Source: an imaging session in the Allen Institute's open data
# Inhibitory neurons in visual cortex bear the trace of an image for minutes, even after the mouse stops working

For 33 minutes, a mouse in training reported changes in a stream of photographs. Then she broke into a sprint and largely abandoned the task, while the photographs kept coming. This accident split the hour into two conditions with the same stimuli and the same 383 inhibitory neurons in primary visual cortex.

The neurons changed much less than the mouse did. They still responded about twice as strongly to a changed image as to a repeated one. They also reflected a memory that the task never asked for: the longer an image had been absent, over a range of minutes, the more strongly they responded to its return. Beneath these visual signals ran a slower one tied to movement. Most cells followed it, but a small, coordinated group of superficial cells built up during rest instead.

## The circuit and the experiment

Cortical inhibitory neurons fall into a few families, known from other work. Parvalbumin cells pool local excitation and quickly restrain the cell bodies of excitatory neurons. Somatostatin cells inhibit dendrites. VIP cells mainly inhibit other inhibitory cells. Neurogliaform cells, common in layer 1 at the surface, spread slow inhibition over their surroundings. Here all families were targeted together with the calcium indicator jGCaMP8s, so any family name given to a recorded cell below is a guess.

The cells lay in eight planes from 32 to 316 µm deep, each 400 µm across and imaged about 11 times a second. They span layer 1, layers 2 and 3, and perhaps the top of layer 4. Signals are percentage changes in fluorescence, an indirect measure of firing. A cell's "early response" is its rise 50–200 ms after an image appears, well before the typical lick at 380 ms.

The mouse, a four-month-old female, was head-fixed on a running disc. She had reached the stage of training at which natural photographs replace gratings. One of eight images flashed for 250 ms every 750 ms, with grey in between. The image changed 166 times, and a prompt lick after a change earned a reward. No flashes were omitted.

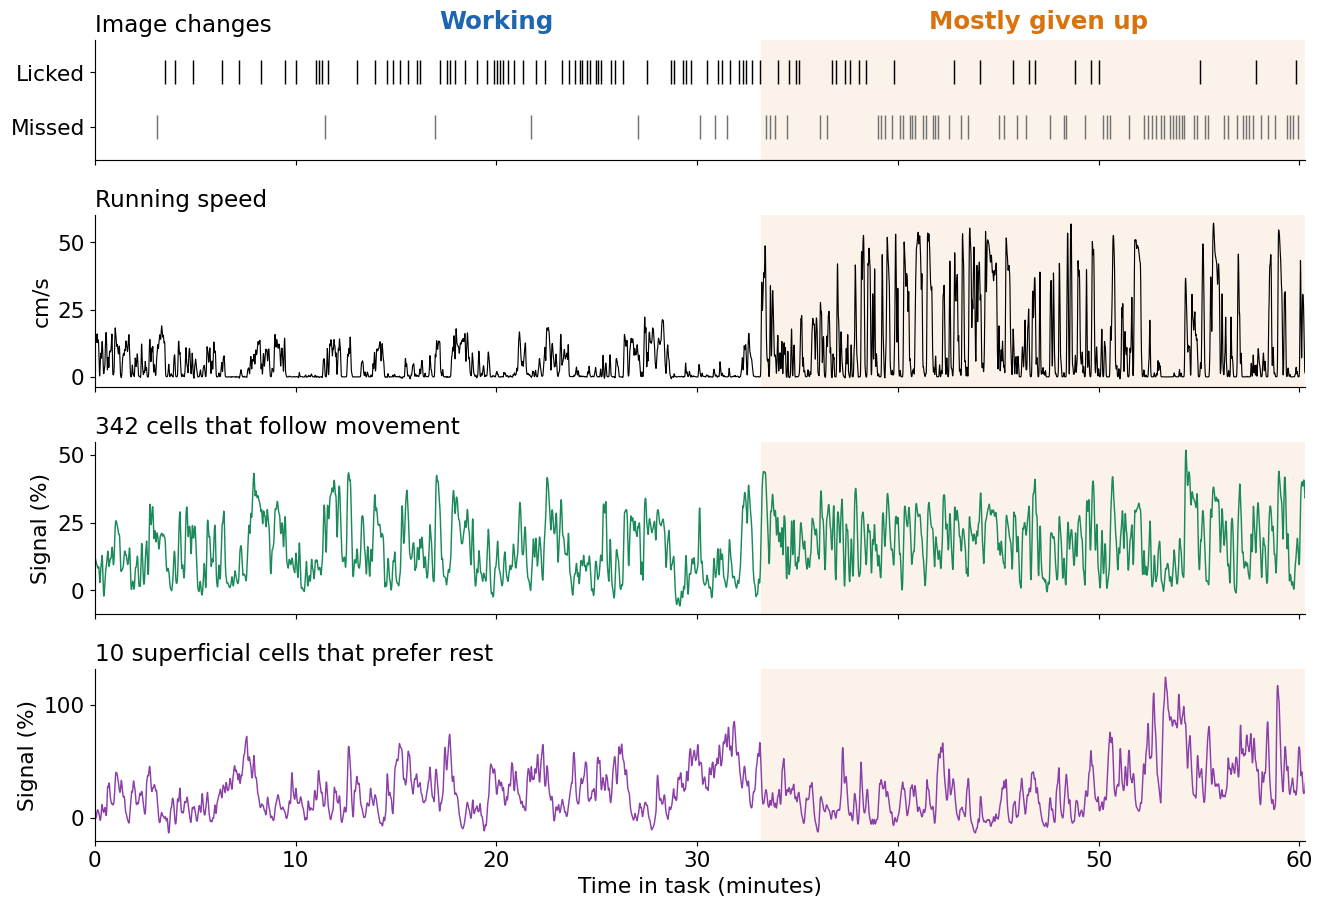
The figure shows the turn in behaviour, above the average signals of two groups of cells described later. Performance faded over several minutes, and the boundary is drawn at the first sprint. While working, the mouse caught 64 of 72 changes (89%), leaving aside a few with free rewards. She was impulsive, also licking at 24% of repeats that followed a pause in licking. She rarely walked faster than 20 cm/s, and briefly halved her pace at each flash.

Afterwards she caught 22 of 87 changes (25%), licked at 13% of such repeats, and alternated rests with sprints of around 50 cm/s. She still touched the spout often, but mostly during fast running and out of step with the flashes. She had received 69 rewards by the turn, so satiety is a plausible cause.

## 1. The change signal survives giving up

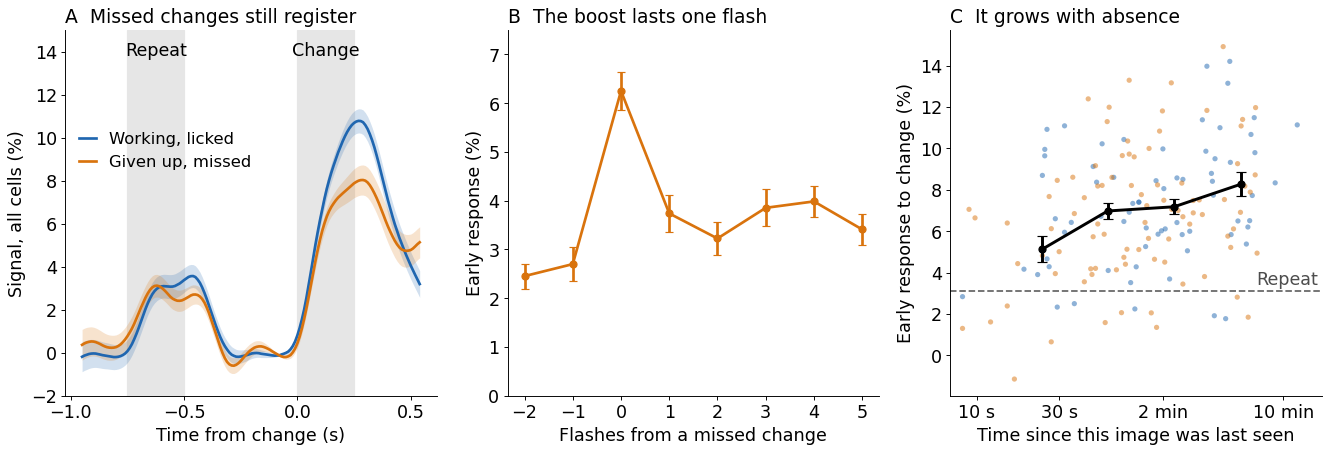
A changed image drew an average early response of 7.1%, against 3.1% for the repeat just before it. The two responses had separated within about 70 ms of image onset. Of the 383 cells, 201 responded reliably more to changes, and none reliably less. All eight images showed the effect, evoking 1.8 to 2.8 times their usual response when they arrived as the change. The contrast was threefold in the upper four planes and twofold in the lower four.

Most of this signal remained when the mouse ignored it (panel A; bands and bars are standard errors). Changes she caught while working evoked 7.4%, after a repeat response of 3.1%. Changes she missed after giving up evoked 6.3%, after 2.7%. The extra response to change thus kept about four-fifths of its size, with a plausible range from 57% to 118%. It was also clear on 49 misses during which she was standing still, so neither licking nor running is needed to produce it.

The population was informative on single flashes. A readout of its activity, built from the working period, ranked a held-out caught change above a repeat 91% of the time, where chance is 50%. Applied unaltered to the later missed changes, it scored 86%.

Engagement may still add something. The response on misses was modestly smaller, and the gap widened as the time of the lick approached, although by then she was also braking to lick. The same readout could not tell which repeats would provoke a mistaken lick (53%). In this mouse, then, neither kind of error looks mainly like a failure of this visual signal. Its link to action was probably lost further downstream.

## 2. The cells adapt in one flash and recover over minutes

The extra response was spent almost at once (panel B). On missed changes, where drinking does not intrude, the early response fell from 6.3% to 3.7% by the second flash. That is close to the 3.4% average for all later repeats. One 250 ms exposure did most of the adapting.

Recovery was far slower (panel C, where each dot is one change). An image returning within 30 seconds of its last appearance evoked 5.1%. After an absence of 30 seconds to four minutes it evoked about 7%, and after more than four minutes, 8.3%. Other images filled these gaps, so the trace was specific to the image. Longer gaps also held more of them, so either time or intervening images could be what erases it.

Each doubling of the absence added 0.63 ± 0.14 percentage points. This figure allows for which images were involved, running, reward, background activity and time in the session. None of 5,000 shuffles produced so strong a relationship. The slope was similar while the mouse worked (0.50 per doubling) and after she gave up (0.67), and had the same sign in all eight planes. Among absences longer than a minute, much too long for leftover calcium to explain, it was marginal for the early response but clear over the whole flash.

General alertness is an unlikely cause, because the length of the absence did not predict the response to the flash just before the change. The long memory was only one influence among several: it explained about an eighth of the remaining variation between changes, and it did not predict how quickly the mouse licked.

A likely mechanism is adaptation in the image-specific excitatory pathways that feed these cells. A published model of this task detects changes using synapses that weaken with use and recover with a time constant of 1.5 seconds (Hu and colleagues, 2021, PLoS Computational Biology). Such synapses could produce the drop after one flash, but they could not distinguish one minute of absence from five. A slower process is needed. Stimulus-specific repetition effects that persist for minutes are known in monkey visual cortex (Peter and colleagues, 2021, Cell Reports). Whether the trace here resides in cortex, thalamus or feedback from higher areas is unknown.

## 3. Deep cells follow the image, while layer 1 cells dip and climb between images

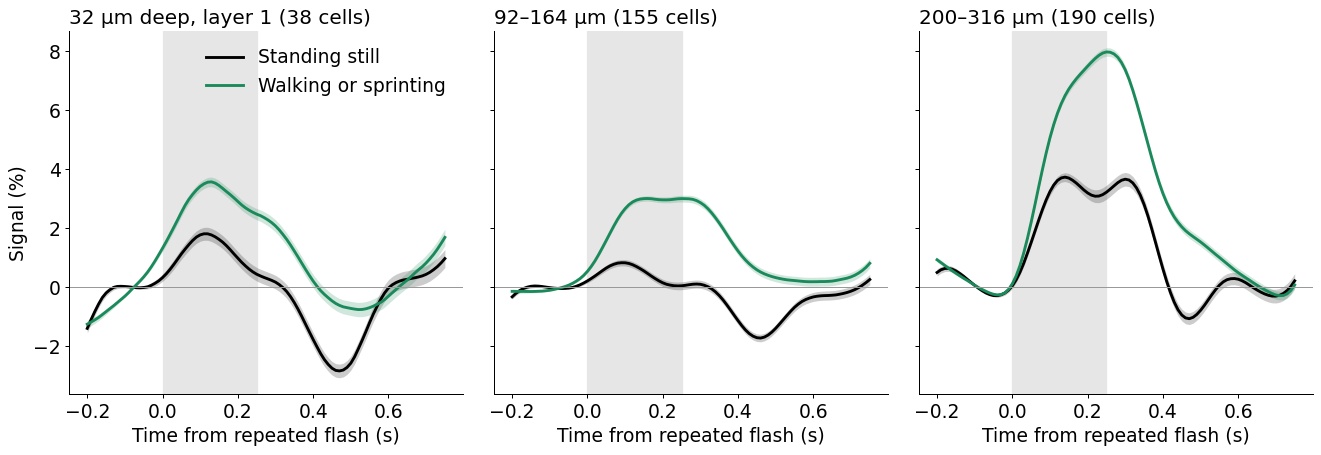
The same repeated flash, shaded grey in the figure, produced different waveforms at different depths. The 190 cells at 200–316 µm gave an average early response of 4.9%, against 1.9% for the 193 cells above them. The dimness of the upper planes exaggerates this gap, which was about twofold relative to each cell's own range of activity. Deep cells stayed active throughout the flash. This fits their position nearer the layer where thalamic input arrives, and the probable presence of more parvalbumin and somatostatin cells among them.

Layer 1 cells peaked briefly and faded while the image was still on. In the stationary mouse they then dipped 3.0% below their pre-flash level, about 200 ms after the image vanished, and climbed back. The dip was present in their raw fluorescence, so it is not a product of correcting for background glow. Over all repeats, a reliable climb during the grey interval occurred in 21 of 38 layer 1 cells (55%), against 49 of 190 deep cells (26%). That contrast owes much to locomotion. In stillness, 40–50% of deep cells climbed too, although the average deep climb was less than a third of that in layer 1.

In well-trained mice, VIP cells ramp up between familiar images and are suppressed when the image arrives, whereas novel images excite them (Garrett and colleagues, 2020, eLife). The climbing cells here only partly match. Of 136 such cells across all depths, 74 were also excited by the flash and only about ten appeared suppressed. That could mark an intermediate stage of familiarity, or simply a mixture of cell families.

It is tempting to call the climb anticipation. However, in layer 1 of the stationary mouse it levelled off about 150 ms before the next flash, and was nearly as large after she gave up (3.1%) as before (3.5%). The preceding dip was also widespread, reliable in about two-thirds of all cells during stillness. Recovery from a circuit-wide lull after each image explains the climb at least as well as expectation does. Omitted flashes would be needed to separate the two.

## 4. Movement rivals the images, and a walk does most of what a sprint does

Movement raised activity in 342 cells (89%), called movement cells here. The median cell's signal was 17 percentage points higher during locomotion than at rest, several times its response to a flash. Much of that advantage arises because calcium accumulates during sustained firing. In estimated firing, the step from rest to locomotion was about as large as the swing over one flash cycle, and exceeded it in only a little over half the cells. Cells largely kept their relationship to running across the turn in behaviour, with a correlation of 0.84 between the two periods.

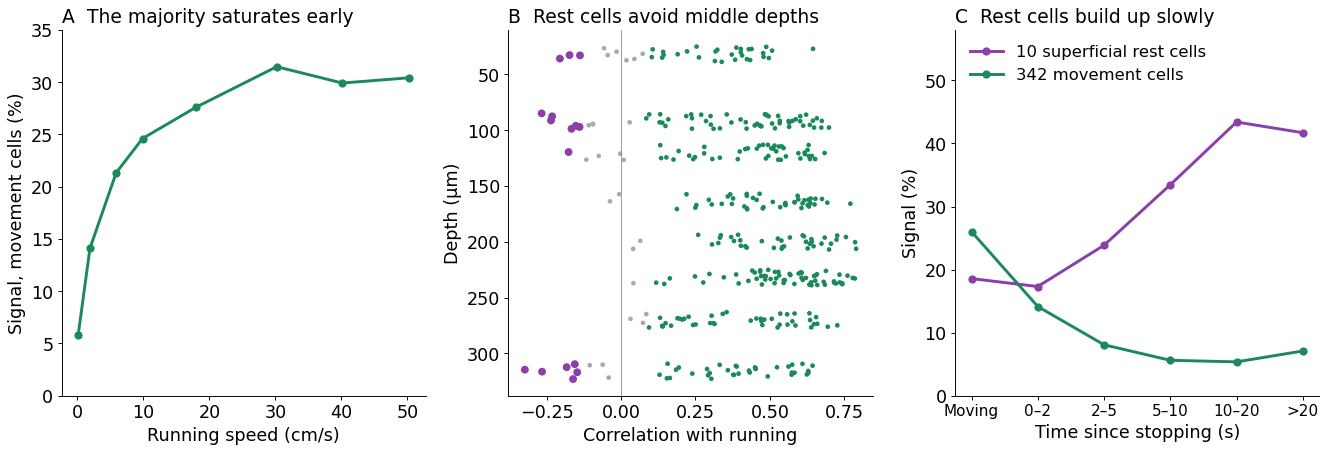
The sprints exposed a ceiling (panel A). In the later period, movement cells averaged 6% at rest, 25% at about 10 cm/s and only 30% at about 50 cm/s. Three-quarters of the rise was complete at a walk. This is why their trace in the first figure looks so similar on both sides of the turn.

Locomotion also enlarged and prolonged the visual response, as the green curves in the depth figure show. In cells at 92–164 µm, the signal 200–350 ms after onset was only 0.1% in the stationary mouse. It was 3.1% during walking in the working period and much the same, 3–4%, during sprinting after she gave up. In deep cells the three values were 3.7%, 7.8% and 8.2%. What mattered was whether the mouse moved, much more than how fast or whether she was working.

Locomotion is known to increase activity in VIP, somatostatin and parvalbumin cells during visual stimulation (Pakan and colleagues, 2016, eLife). The early plateau suggests a switch of brain state, probably involving acetylcholine and stronger local excitation. Saturation of the indicator could contribute, and arousal was not measured apart from movement.

## 5. A small group of superficial cells builds up together during rest

Sixteen cells were modestly but reliably less active during running, in both periods. Ten lay at 32–120 µm and six in the deepest plane. None was among the 191 cells at 164–270 µm (panel B of the last figure).

The superficial ten did not simply switch on when the mouse stopped (panel C). Their signal averaged 17% in the first two seconds of rest, about 34% at five to ten seconds, and 43% at ten to twenty seconds. Movement cells completed most of their fall within five seconds. The slow rise occurred both before and after the mouse gave up. It appeared in 15 of the 18 rests that lasted longer than 20 seconds, which began from about 23%.

These cells also fluctuated together. Although they were typically 170 µm apart, their activity had an average pairwise correlation of 0.64. It remained 0.61 after allowing for running and for the activity of the majority, so they share something beyond a preference for stillness. They are probably the clearest members of a larger set, since about twenty other cells, mostly in the upper four planes, tracked their average with correlations above 0.5. The ten were nonetheless visual cells, with early responses of 1.5% to repeats and 6.3% to changes.

A slow recovery of blood vessels after running could mimic such a rise, but the tissue immediately around these cells stayed almost flat while they brightened. The six deep cells are doubtful, because their preference for rest appeared only after subtracting background glow.

Work that identified inhibitory cells by their genes found a preference for quiet states in a putative layer 1 VIP type and in one neurogliaform subtype, among others. Across types, that preference went with receptors through which acetylcholine inhibits a cell (Bugeon and colleagues, 2022, Nature). A reasonable guess is that these cells belong to one such type and are gradually released as acetylcholine wanes. If so, part of superficial inhibition passes from one set of cells to another over the first ten to twenty seconds of rest.

## 6. Almost no cell ignores the images, and a few stand far apart

The flash rhythm modulated 378 of the 383 cells, whereas randomly displaced flash times picked out none. Most cells (303) were excited on average. Only two showed no flash response, image preference or change response, and both followed running. Thousands of flashes can reveal very small effects, some borrowed from surrounding tissue, and wholly silent neurons would not have been found. Eleven cells appeared suppressed by images, but their raw fluorescence mostly rose, so even that small count is doubtful.

Inhibitory activity also depended on what was shown. Two-thirds of the cells (258) distinguished among the images, and 80% of those favoured one of the same three. The population's estimated firing identified a held-out repeated image 92% of the time, against a chance level of 12.5%. Accuracy was the same before and after the mouse gave up. Shared favourites are expected if these cells pool nearby excitatory neurons that all view the same part of each photograph.

The most unusual cells marked two extremes. Two cells at 316 µm, about 110 µm apart, rose by more than 30% over an average flash, about twelve times the median cell. They responded to all eight images and were only weakly related to running. They resemble parvalbumin cells with strong feedforward input. By contrast, one cell at 120 µm held a signal of 54% during runs of its best image and 2% during its worst. Another, at 270 µm, ranged from 105% to 13%. Such selectivity might suit somatostatin cells, though each responded well to three or four of the eight images.

## 7. An apparent reward response is probably partly tissue movement

When the mouse licked and drank, 101 cells brightened and 109 dimmed, most strongly in the deep planes. This looks like a division of the inhibitory population into cells excited and suppressed by reward. Yet a brief version accompanied unrewarded licks, and cells seen twice gave a further warning.

Eighteen pairs of outlines in adjacent planes appeared to be single neurons. In all three deep pairs, the upper copy brightened by 10–20% during licking while the lower copy dimmed slightly or stayed flat. Firing should brighten both copies, but a neuron can move toward one focal plane and away from another. Other deep cells' lick responses were closely predicted by how they followed this sign of displacement when the mouse was not licking (correlation 0.88).

The brain therefore probably shifts as the mouse reaches for the spout, and any true reward signal cannot be separated from that shift. The running effect passed the same check, with matching signs in 17 of the 18 pairs. The change response and its long memory both appeared on missed changes, when she was not drinking.

## What this suggests about the circuit

In this one mouse, inhibitory activity reflected which image was present, how recently it had appeared, and whether the animal was moving or had been resting for a while. Commitment to the task added comparatively little, although it is confounded here with time, satiety and style of running.

Excitatory neurons were not recorded, so the effect of this inhibition remains a guess. The simplest reading is that it scales with the excitation it must balance. On that reading, a long-absent image provokes more of both, and the visual system keeps a record of the last several minutes whether or not the animal is using it.

